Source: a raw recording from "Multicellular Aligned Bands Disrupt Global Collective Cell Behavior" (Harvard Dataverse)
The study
The authors confine primary pig aortic valve interstitial cells to microcontact-printed circular collagen islands, nominally 400 µm across, on polyacrylamide gels of about 20 kPa, and follow how the cells organise and behave as a group. The collection also holds untreated islands imaged about daily and islands depleted of calcium with EDTA.

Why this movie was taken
It is one of several 24 h time-lapses of untreated islands, not chosen for what it shows. Cell type is inferred from the paper, as files are unlabelled. Grey is phase contrast; red is the authors' overlay, inferred to be propidium iodide (dead-cell nuclei), applied at the start. Red is uncalibrated and changes across the whole experiment, so fading does not mean recovery or clearance. One panel, 50 frames; 30 min per frame (0 to about 24.5 h) and about 1 µm per pixel are inferred, with no printed clock or scale bar. Culture age at the start is unknown and no stimulus is recorded. The crop follows the island; any black margins are outside the camera field. Grey was divided by each frame's median; abrupt whole-frame focus or shading changes are artefacts.

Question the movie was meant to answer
How do the arrangement, shape and movement of cells in a confined island, and the positions of red-marked nuclei, change or stay the same over about a day?

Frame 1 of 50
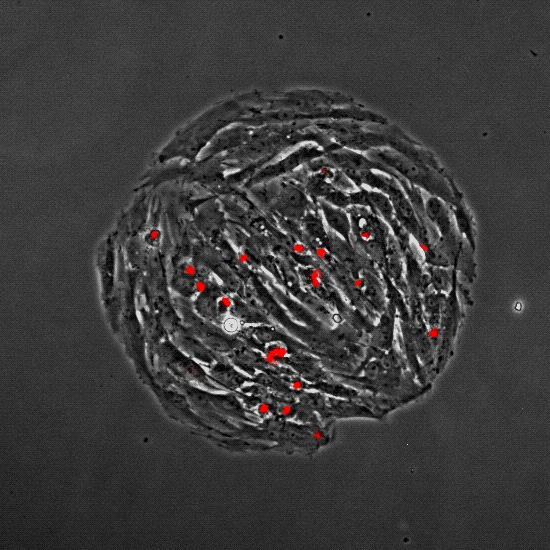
Valve interstitial cells are the fibroblast-like cells that maintain the aortic leaflet's matrix. They pull on collagen through integrins and actomyosin and on each other through cadherin junctions, and when activated they become contractile myofibroblasts. Here the printed collagen confines a colony on a compliant gel, so tension must be balanced between cell-cell contacts and adhesions to the island. The movie asks whether that collective arrangement, and the location of death within it, holds over a day without a recorded stimulus.

The colony is already confluent and ordered. Rim cells lie stretched along the circular boundary, while interior spindle cells form a roughly parallel diagonal band, so the two alignments must meet at an angle in places. Near the lower edge, the margin bows inward as a smooth arc between two anchored points, suggesting a contractile edge spanning a stretch without adhesion, though a printing defect could also explain it.

Propidium iodide, which enters only cells with ruptured membranes, marks well over a dozen compact nuclei, mostly inside the rim, so these cells died before or around the start. Neighbours remain spread around them, without open gaps. One unlabelled, phase-bright round cell in the interior may be dividing or detaching; a single frame cannot tell.

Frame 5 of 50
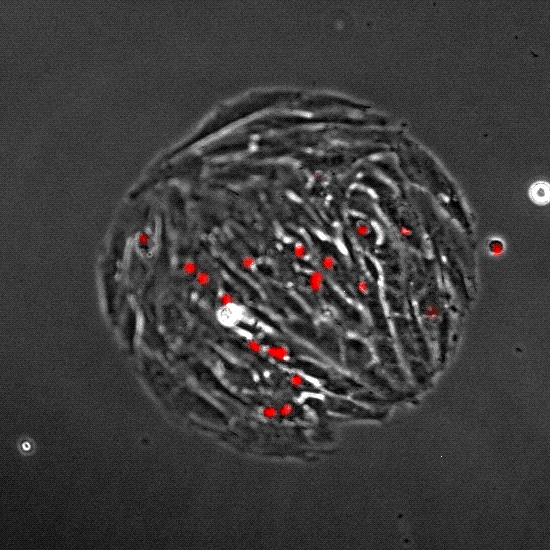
The living cells keep remodelling while the colony holds its shape: over about 2 h the rim stays circumferential, the diagonal interior band persists, and the concave lower edge remains. Toward the right, long steep cell borders become more continuous, suggesting neighbours are sliding and aligning, although softer focus hides finer detail.

Right of centre, one interior cell rounds into a bright ring, becomes a lobed, blebbing body half an hour later, then is no longer distinct among curved, spread cells. That pace fits mitotic rounding, cytokinesis and respreading, but I cannot resolve two daughters, so death or extrusion remains possible. The round cell left of centre is not inert: it puts out short processes, then bright loop-like lobes for about an hour, and is compact again by the end. It stays unlabelled and does not split, so it could be blebbing or failing to spread rather than dividing.

Propidium-iodide-marked nuclei are mostly retained, but one leaves the lower cluster and another near the right rim shifts inward; their living neighbours are probably carrying them. A marked body outside the island has an unknown origin.

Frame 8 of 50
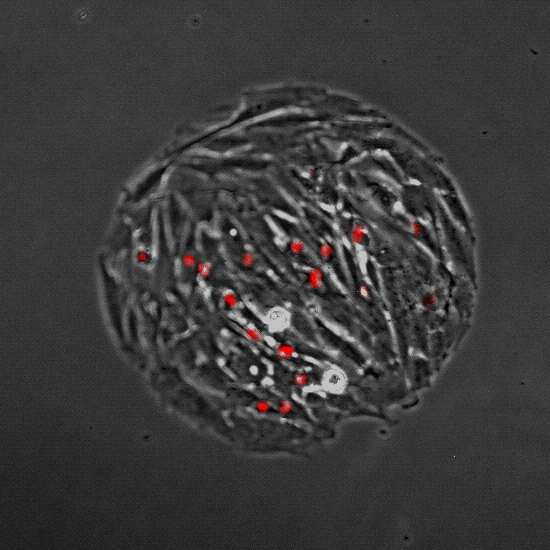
The living sheet keeps exchanging neighbours inside a nearly fixed boundary. Over about 1.5 h, the curved cells in the upper-right interior give way to straighter spindles, while the diagonal band persists. The lower margin sharpens into a tighter concave notch, consistent with actomyosin tension along an unsupported edge, and the upper-left rim becomes stepped, probably as a rim cell draws inward or slides along the edge.

The long-rounded, unlabelled cell slides roughly 45 µm inward, accelerating late, away from its marked neighbour. It therefore seems weakly anchored, perhaps carried over the sheet by cells beneath. A second unlabelled round cell appears by frame 7 near the notch and persists. It could be entering mitosis, detaching, or a floating cell that has settled.

Most propidium-iodide-marked nuclei barely shift, so they remain held among living cells. Right of centre, one briefly splits into two spots beside a ring-like, vacuole-like body; engulfment or nuclear fragmentation is possible. The marked body outside disappears by frame 6, suggesting it was loose.

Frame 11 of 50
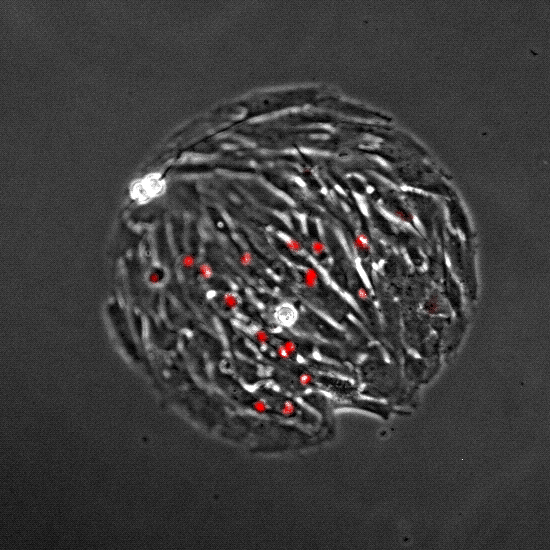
The colony now appears to be proliferating while holding its pattern. On the upper-left rim, a stretched cell shortens and thickens into a bright spindle, then within half an hour becomes two touching round bodies. This is the clearest division so far: the cell probably loosened its adhesions for mitosis and is now in or just past cytokinesis. An interior cell also rounds at frame 10 and is spread again by frame 11, fast enough for mitosis, though I cannot assign daughters.

The round cell near the notch flattens into a granular, elongated body, so it was probably respreading after division or newly attaching rather than detaching. The long-rounded central cell nearly stops moving and stays round.

Left-rim cells are sliding counterclockwise along the island edge, roughly 20 µm per hour: their outward bulge travels down the boundary and the margin behind it, below the dividing cell, falls inward. The leftmost propidium-iodide-marked nucleus moves about 24 µm the same way, mostly parallel to the rim, so the stream probably carries it. It comes to lie against a dark, vacuole-like body; engulfment by a neighbour is possible but unproven. The notch keeps a taut, curved edge, consistent with contractility.

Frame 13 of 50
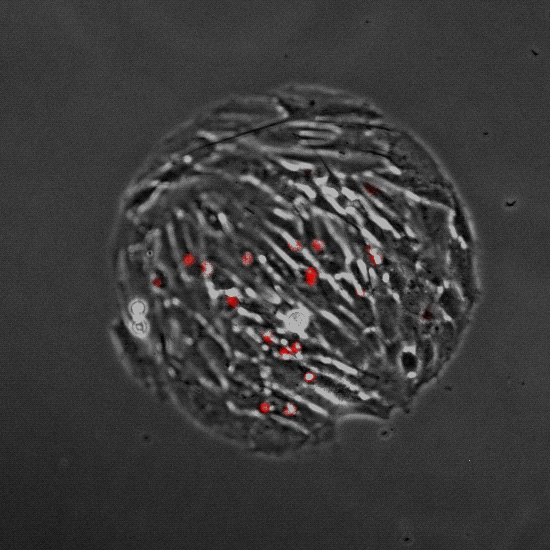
The colony is still proliferating, and new daughter cells fit themselves into the existing alignment. The paired round bodies on the upper-left rim flatten within half an hour, and by an hour they are thin spindles lying along the boundary. This confirms a division: the daughters re-adhere quickly, probably guided by the island edge and neighbouring cells. Near the left margin, a second cell rounds at frame 12 and becomes two touching bodies by frame 13, most likely another division. The long-rounded central cell still does neither, so ordinary mitosis is increasingly unlikely for it.

On the right, two propidium-iodide-marked nuclei travel in opposite directions along the diagonal spindle axis: one about 40 µm toward the band's upper-left end, faster in the second half hour, the other about 19 µm the opposite way. Living neighbours are probably sliding past each other in antiparallel lanes and dragging dead remnants along. Most other marked nuclei barely move. A dark body with bright ends appears near the lower right; it may be a vacuole or a rounding cell.

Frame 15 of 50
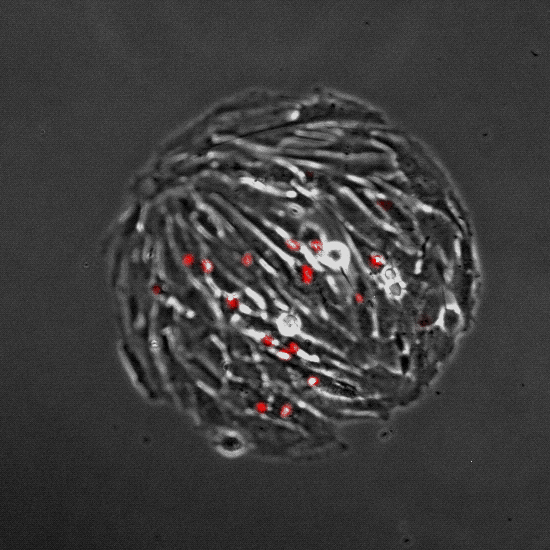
The colony continues to divide while its interior band keeps its alignment. The cell pair near the left margin has already flattened half an hour later, supporting division and rapid respreading. The dark lower-right body becomes a bright, lobed cell at frame 14, then two thin dark bodies lie end to end nearby at frame 15. It was therefore more likely a dividing cell than a vacuole. By frame 15, another touching pair lies beside a marked nucleus on the right, probably new daughters, and a central cell has rounded into a bright ring. A round body that appears on the lower-left rim at frame 14 may be mitotic or newly settled.

The lower notch becomes shallower, so this edge can advance again rather than only tighten. The left margin also pushes outward again as the next rim cells slide into the stretch that had fallen inward, while spindles fan from a pinched rim point above it, probably an adhesion focus.

The upper-right propidium-iodide-marked nucleus reverses, moving about 26 µm back down the spindle axis during the second half hour. Cell sliding can therefore switch direction; most other marked nuclei stay put.

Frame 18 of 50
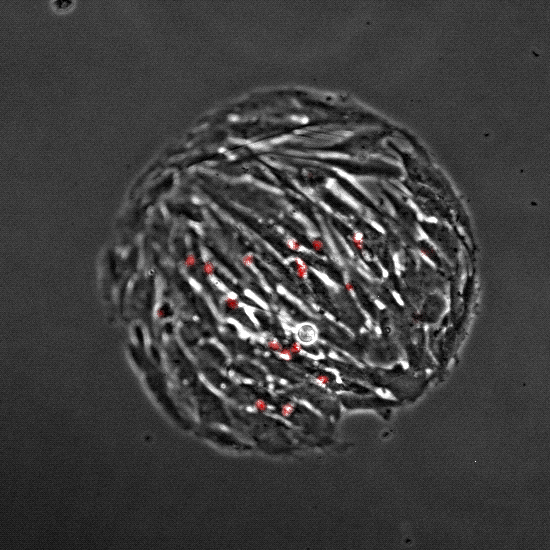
The colony goes through several more divisions in 1.5 h, yet the new cells join the existing alignment without disrupting it. The ring-shaped cell right of centre becomes two stacked bodies at frame 16 and has respread by frame 18. Near the right rim, another cell also pairs at frame 16, then flattens. The earlier pair beside the marked nucleus spreads within half an hour, which supports the daughter-cell reading. Left of centre, a cell beside a marked nucleus thickens into a bright mass at frame 17 and is thin again by frame 18, a brief contraction or rounding. The round body on the lower-left rim flattens along the edge, so it is alive, whether post-mitotic or newly attached. The long-rounded cell drifts about 20 µm without dividing.

Antiparallel sliding continues: the faint upper-right propidium-iodide-marked nucleus travels about a sixth of the island's width toward the right rim, accelerating, while a brighter one nearby moves about half as far the opposite way. The leftmost marked nucleus keeps moving down the left side, some 25 µm, in step with the rim cells sliding counterclockwise outside it.

The notch reopens by frame 16 into a squarer bay, reversing its earlier shallowing, probably reflecting shifting adhesion and contraction. The left margin bulges outward as a second group of rim cells arrives there.

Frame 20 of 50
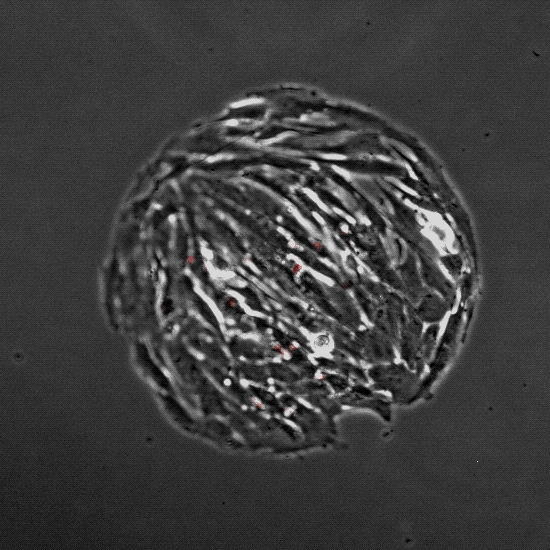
The colony keeps reshaping individual cells while the diagonal band holds. Beside a marked nucleus right of centre, a cell rounds into a bright ring at frame 19, but by frame 20 the ring is gone among thin, branching cell borders. That is fast enough for mitosis and respreading, though no daughter pair is visible. Near the right rim, a cell becomes thick and bright in the second half hour, probably rounding for division or contracting; softer focus may exaggerate its size.

The long-rounded cell slides about 18 µm along the band, mostly in the second half hour, still without dividing, which again suggests weak anchorage. The notch turns from a squared bay into a smooth arc ending in a sharper spike, as expected if contractile tension pulls between two anchored corners. The left bulge merges into a smoother margin.

Propidium iodide signal dims across the island and some spots become undetectable, but those still visible mostly stay put. This does not show clearance: the dark body beside the leftmost faded nucleus remains.

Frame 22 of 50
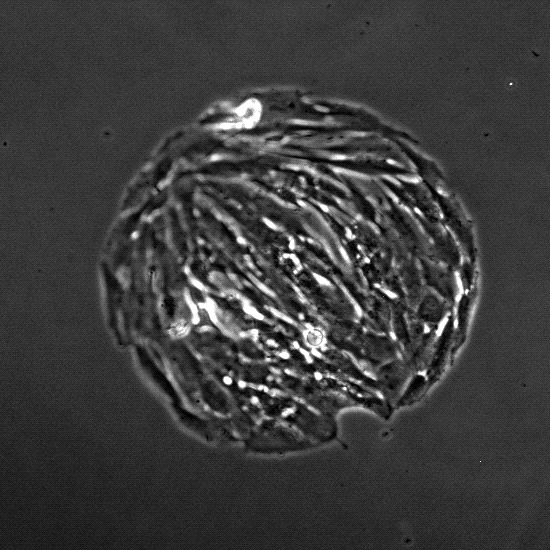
The colony is still cycling cells through division within a stable pattern. The thickened cell near the right rim gives way within half an hour to a lobed upper body and a slender lower one, and by an hour both have spread among the rim spindles. This favours division over simple contraction, though softer focus blurs the daughters' borders. On the upper-left rim, a stretched cell rounds into a bright ring, then becomes a hooked body with an extended tail. Left of centre, another cell rounds at frame 21 and is elongated and spreading again by frame 22. Both sequences fit mitosis, but I cannot count daughters in either. A granular round body now lies near the left dark body and could be dividing, dying or detaching.

The long-rounded cell reverses by about 9 µm, mainly in the second half hour, without dividing. The notch stays a taut arc between sharp corners.

Propidium iodide is no longer detectable anywhere, so dead nuclei cannot be located by it; bright granular remnants persist where some were marked, so this is not evidence of clearance.

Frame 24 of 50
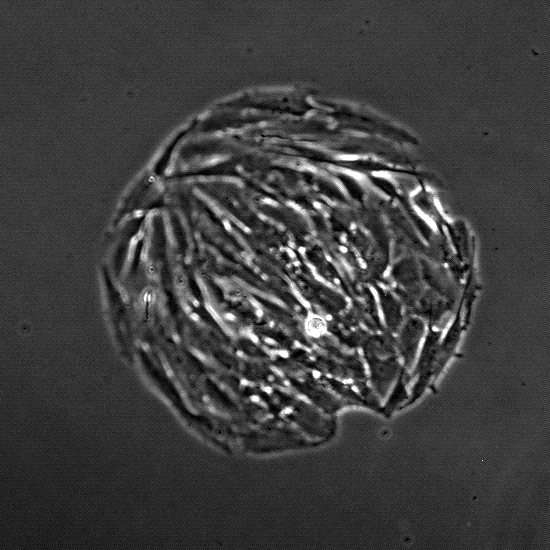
The colony's edge gives way at a second site: over the hour, the upper-right rim draws inward by roughly 15 µm, first as a small step and then as a clear indentation. Cells there become thick and bright-bordered, and thin dark strands cross the recess, probably retraction fibres left where adhesions failed. Contraction outcompeting local adhesion could explain it, but so could rim cells sliding along the edge and leaving a gap behind them; rounding for division may also contribute. The lower notch persists while its left lip loses its spike and becomes rounder.

The hooked upper-left rim cell flattens within half an hour and blends into the rim spindles, and the thick cell left of centre also thins, supporting respreading after mitosis. Spindles converge more sharply on the upper-left rim point, consistent with focused tension. Inside the right rim, broader cells with curved borders contrast with the persistent diagonal band.

The long-rounded cell slides about 13 µm, then stalls. The granular left body shrinks and shifts toward the upper-left rim, leaving its fate unclear. Propidium iodide remains undetectable.

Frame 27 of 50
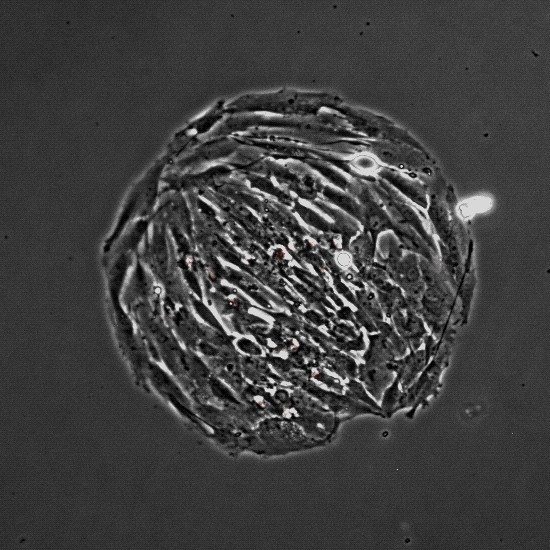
The colony's edge switches back to advance. The upper-right indentation begins refilling within half an hour, and by frame 27 flat cells cover it with a smooth rim. The lower notch also shallows, by perhaps 5–10 µm, probably as lamellae re-adhere to collagen, but it remains clearly concave. Both retractions were therefore at least partly reversible.

The long-rounded cell moves slightly, then is missing from its place by frame 26, most likely detached, as its weak anchorage suggested. The round cell now right of centre is probably different: a bright body was already there at frame 25, while the old one was still visible. It could be mitotic or detaching. A spindle inside the upper-right rim swells, then thickens into a bright-edged lens with its tails attached, probably entering mitosis. A bright body beside the right rim appears only at frame 27; its origin is unknown.

Faint propidium iodide returns among granular interior remnants as focus sharpens. Many spots reappear within about 5 µm of where they were last marked, so those dead nuclei stayed in the sheet and were not cleared while the signal was missing.

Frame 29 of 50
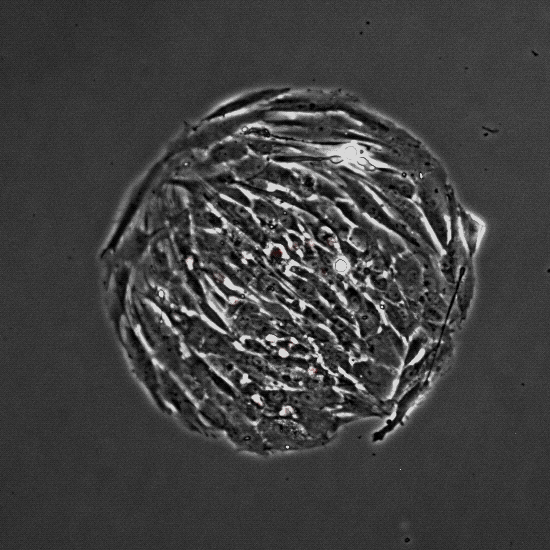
A living cell joins, or re-adheres to, the colony's right rim. The bright body beside that rim broadens its base within half an hour and by an hour is a flat, bright-edged triangle, so it was neither debris nor dying. It may have settled from the medium or be a rim cell respreading after rounding; no partner is visible.

The lens-shaped upper-right spindle rounds fully, then gains looped, bleb-like lobes among splayed strands. Cytokinesis is plausible, but two daughters are not distinct and blebbing death remains possible. The round cell right of centre neither divides nor flattens, making mitosis less likely.

Beside the notch's right corner, a dark rim-cell tip extends slowly, then faster, roughly 45 µm along the circular boundary and past the corner. It probably follows printed collagen across the gap, or hangs unsupported.

The diagonal band holds, and faint propidium iodide signal stays near its previous interior sites, so these dead nuclei are still carried within a moving sheet.

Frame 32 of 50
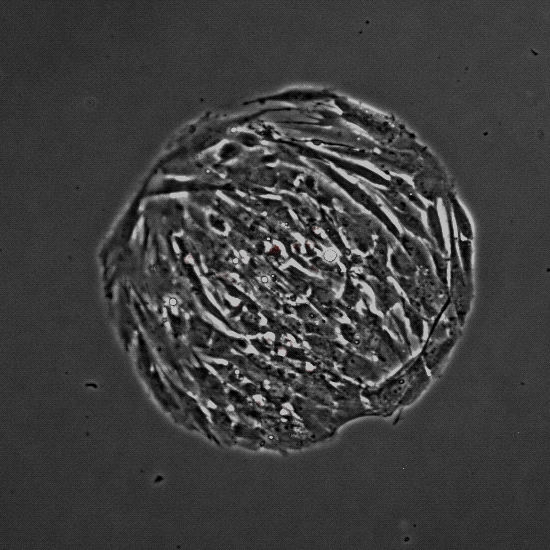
The colony closes its two open edge episodes by flattening cells along the boundary. The blebbing upper-right cell loses its bright lobes within half an hour, leaving curved, spread bodies that lengthen into spindles. Such fast respreading favours the end of mitosis over death, although I cannot assign daughters. The triangular right-rim cell also flattens, becoming part of the smooth margin. In the upper-left interior, another cell draws up into a bright-edged ring at frame 30 only and is elongated again half an hour later, brief enough for mitosis or a contraction.

At the notch, the dark tip holds for half an hour, then withdraws. A thin, granular cell spreads outside the taut dark strand by frame 32, leaving only a short spike, so the long process was probably replaced by broad lamellar adhesion to collagen. On the upper rim, a dark spindle slides about 50 µm clockwise, slowing as it goes, suggesting the edge guides migration as well as shape.

The round cell right of centre drifts about 15 µm, still undivided and unlabelled. A faint propidium-iodide-marked nucleus nearby moves about 20 µm in a similar direction, so the cells beneath are probably carrying both. Most other marked nuclei barely move.

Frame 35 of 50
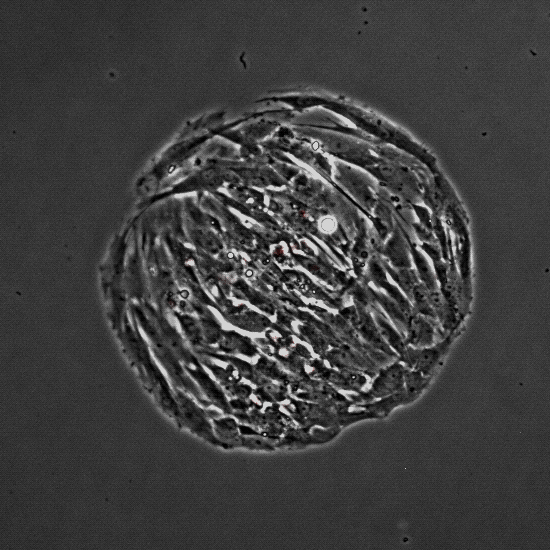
The colony renews its interior within a steady diagonal band while its edge becomes more continuous. In the right interior, a cell gathers into a large, bright, lobed body at frame 33, and slender spindles occupy the site half an hour later. In the upper-left interior, another becomes a bright ring with its tails attached at frame 34, then is gone among spread cells by frame 35. Both fit brief mitotic rounding, but no daughter pair is visible, so transient contraction remains possible.

The taut dark strand inside the lower-right rim disappears as flatter cells fill that zone, and the notch shallows to a gentle bend. Adhesion has probably replaced bridging tension there for now. The upper-left pinch broadens into arched cells, with a small step in the rim.

The round cell right of centre travels steadily about 30 µm toward the upper rim. A nearby propidium-iodide-marked nucleus moves about 19 µm up and leftward, slowing in the last half hour, while the brightest marked cluster stays put. Movement of the underlying sheet probably contributes, but differs locally.

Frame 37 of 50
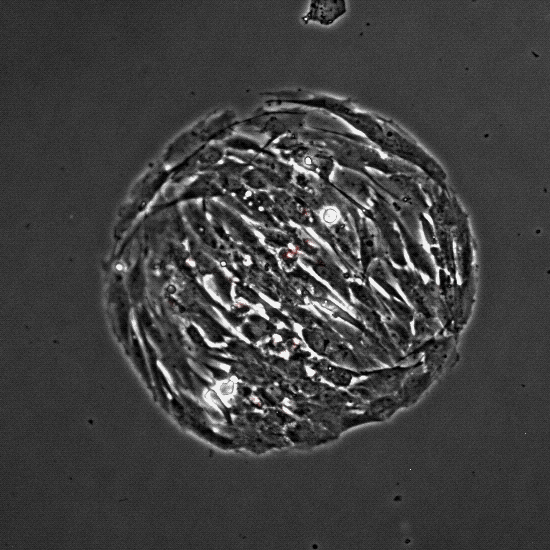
The colony keeps dividing inside its persistent diagonal band. Left of the lower interior, a cell rounds into a bright ring within half an hour, then gives way to two touching bright bodies, most likely daughters in or just past cytokinesis. Farther inward, another cell gathers into a bright-edged lens and is spread again half an hour later, and a granular bright body near the centre thins along the local spindle axis. Mitosis is plausible for both, but no daughters are distinct, and the second could be contracting or damaged.

On the upper-left rim, flat cells fill the small step, leaving a long dark strand inside the new edge. A dark strand also re-forms inside the lower-right rim, farther in than the earlier one, so tension is probably being gathered again between interior spindles and rim cells; sharper focus may help reveal it.

The weakly attached round cell moves about 12 µm toward the upper rim, then stalls. Propidium-iodide-marked nuclei stay in place. The angular, granular body now outside the island is of unknown origin.

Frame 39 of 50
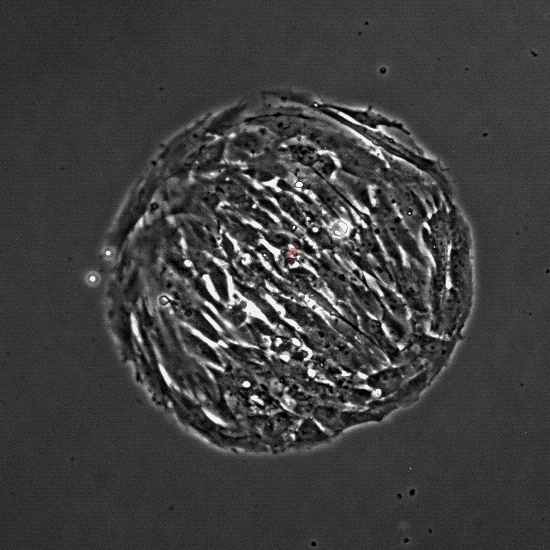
The colony completes one division and relaxes two of its tension lines while the diagonal band holds. The paired bodies in the lower-left interior have flattened within half an hour, confirming viable cells respreading, most likely as daughters. The dark strand inside the lower-right rim fades first, and by frame 39 the upper-left strand has also given way to broad, flat cells. Neighbours have probably spread across both, sharing load through adhesion instead of a taut bundle or process, though softer local focus could hide the upper-left one. On the upper-right rim, a dark spindle separates from its neighbours in the second half hour, leaving a shallow recess, so the edge is locally loosening there.

The round cell reverses about 15 µm away from the upper rim, mostly early. A faint propidium-iodide-marked nucleus beside it moves similarly, while the central cluster stays put, supporting local carriage by living cells. Two small bright bodies drift outward at the left rim, probably loose fragments or shed cells.

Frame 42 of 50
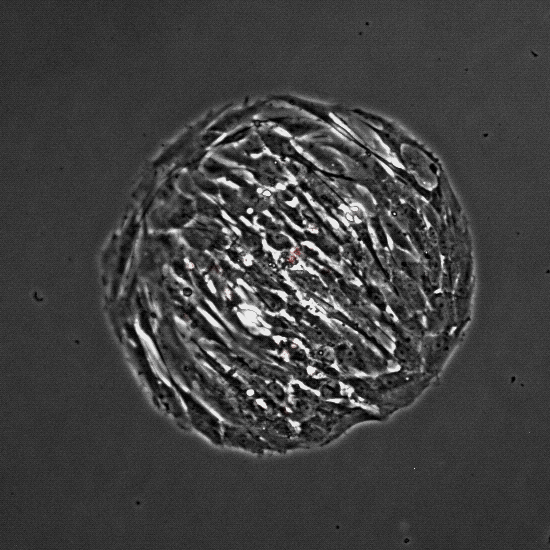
The colony keeps proliferating along its established axis. In the lower-left interior, a broad spindle becomes a sharp-edged block, rounds into a bright ring by frame 41, then half an hour later is a lobed body elongated along the band. This sequence fits mitosis and early cytokinesis, with neighbours probably guiding the division axis, though two daughters are not yet resolved.

The long-rounded cell right of centre changes differently: its single outline becomes folded, then breaks into several bright lobes over 1.5 h. Blebbing, degeneration or late respreading are all possible.

At the upper-right rim, the recess fills and a broad oval cell flattens just inside the edge, so that loosening was reversible. The lower notch stays a shallow arc, its depth changing by no more than a micrometre or two, so tension and adhesion there are close to balanced. The left rim bulges outward. A dark strand is visible again inside the upper-left rim from frame 40, so the relaxation there was at best temporary and may have been a focus effect. The central propidium-iodide-marked cluster barely moves, so the dead remnants remain held amid this turnover.

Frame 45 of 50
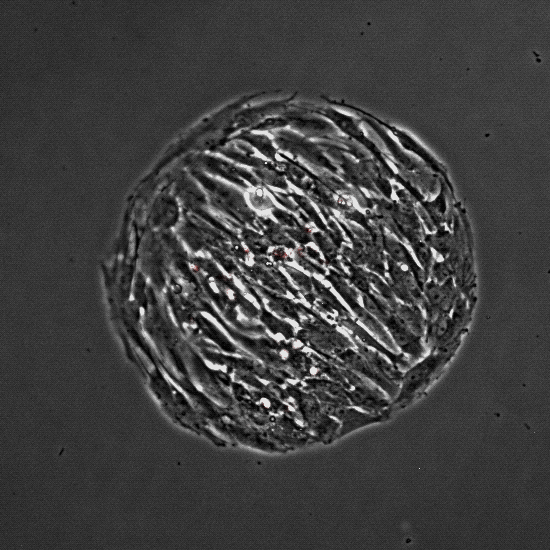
The colony finishes one division and begins another probable one while its diagonal band holds. The lobed lower-left cell becomes two bodies stretched end to end along the band within half an hour, supporting mitosis; they then flatten, one bright-edged body remaining smaller and rounded. Left of the upper interior, a spread cell rounds into a large bright ring only in the last half hour, a pace typical of mitotic entry; the small round body touching it was already there.

The long-rounded cell right of centre briefly looks round again, then shrinks to a cluster of small bright bodies. Degeneration now seems likelier than respreading, though a faint propidium iodide signal there is too weak to confirm death.

The notch shallows steadily to a gentle curve, probably through renewed lamellar adhesion, while the left bulge retracts to a pointed tip. The central propidium-iodide-marked cluster separates slightly into two spots; neighbours may be pulling the remnants apart.

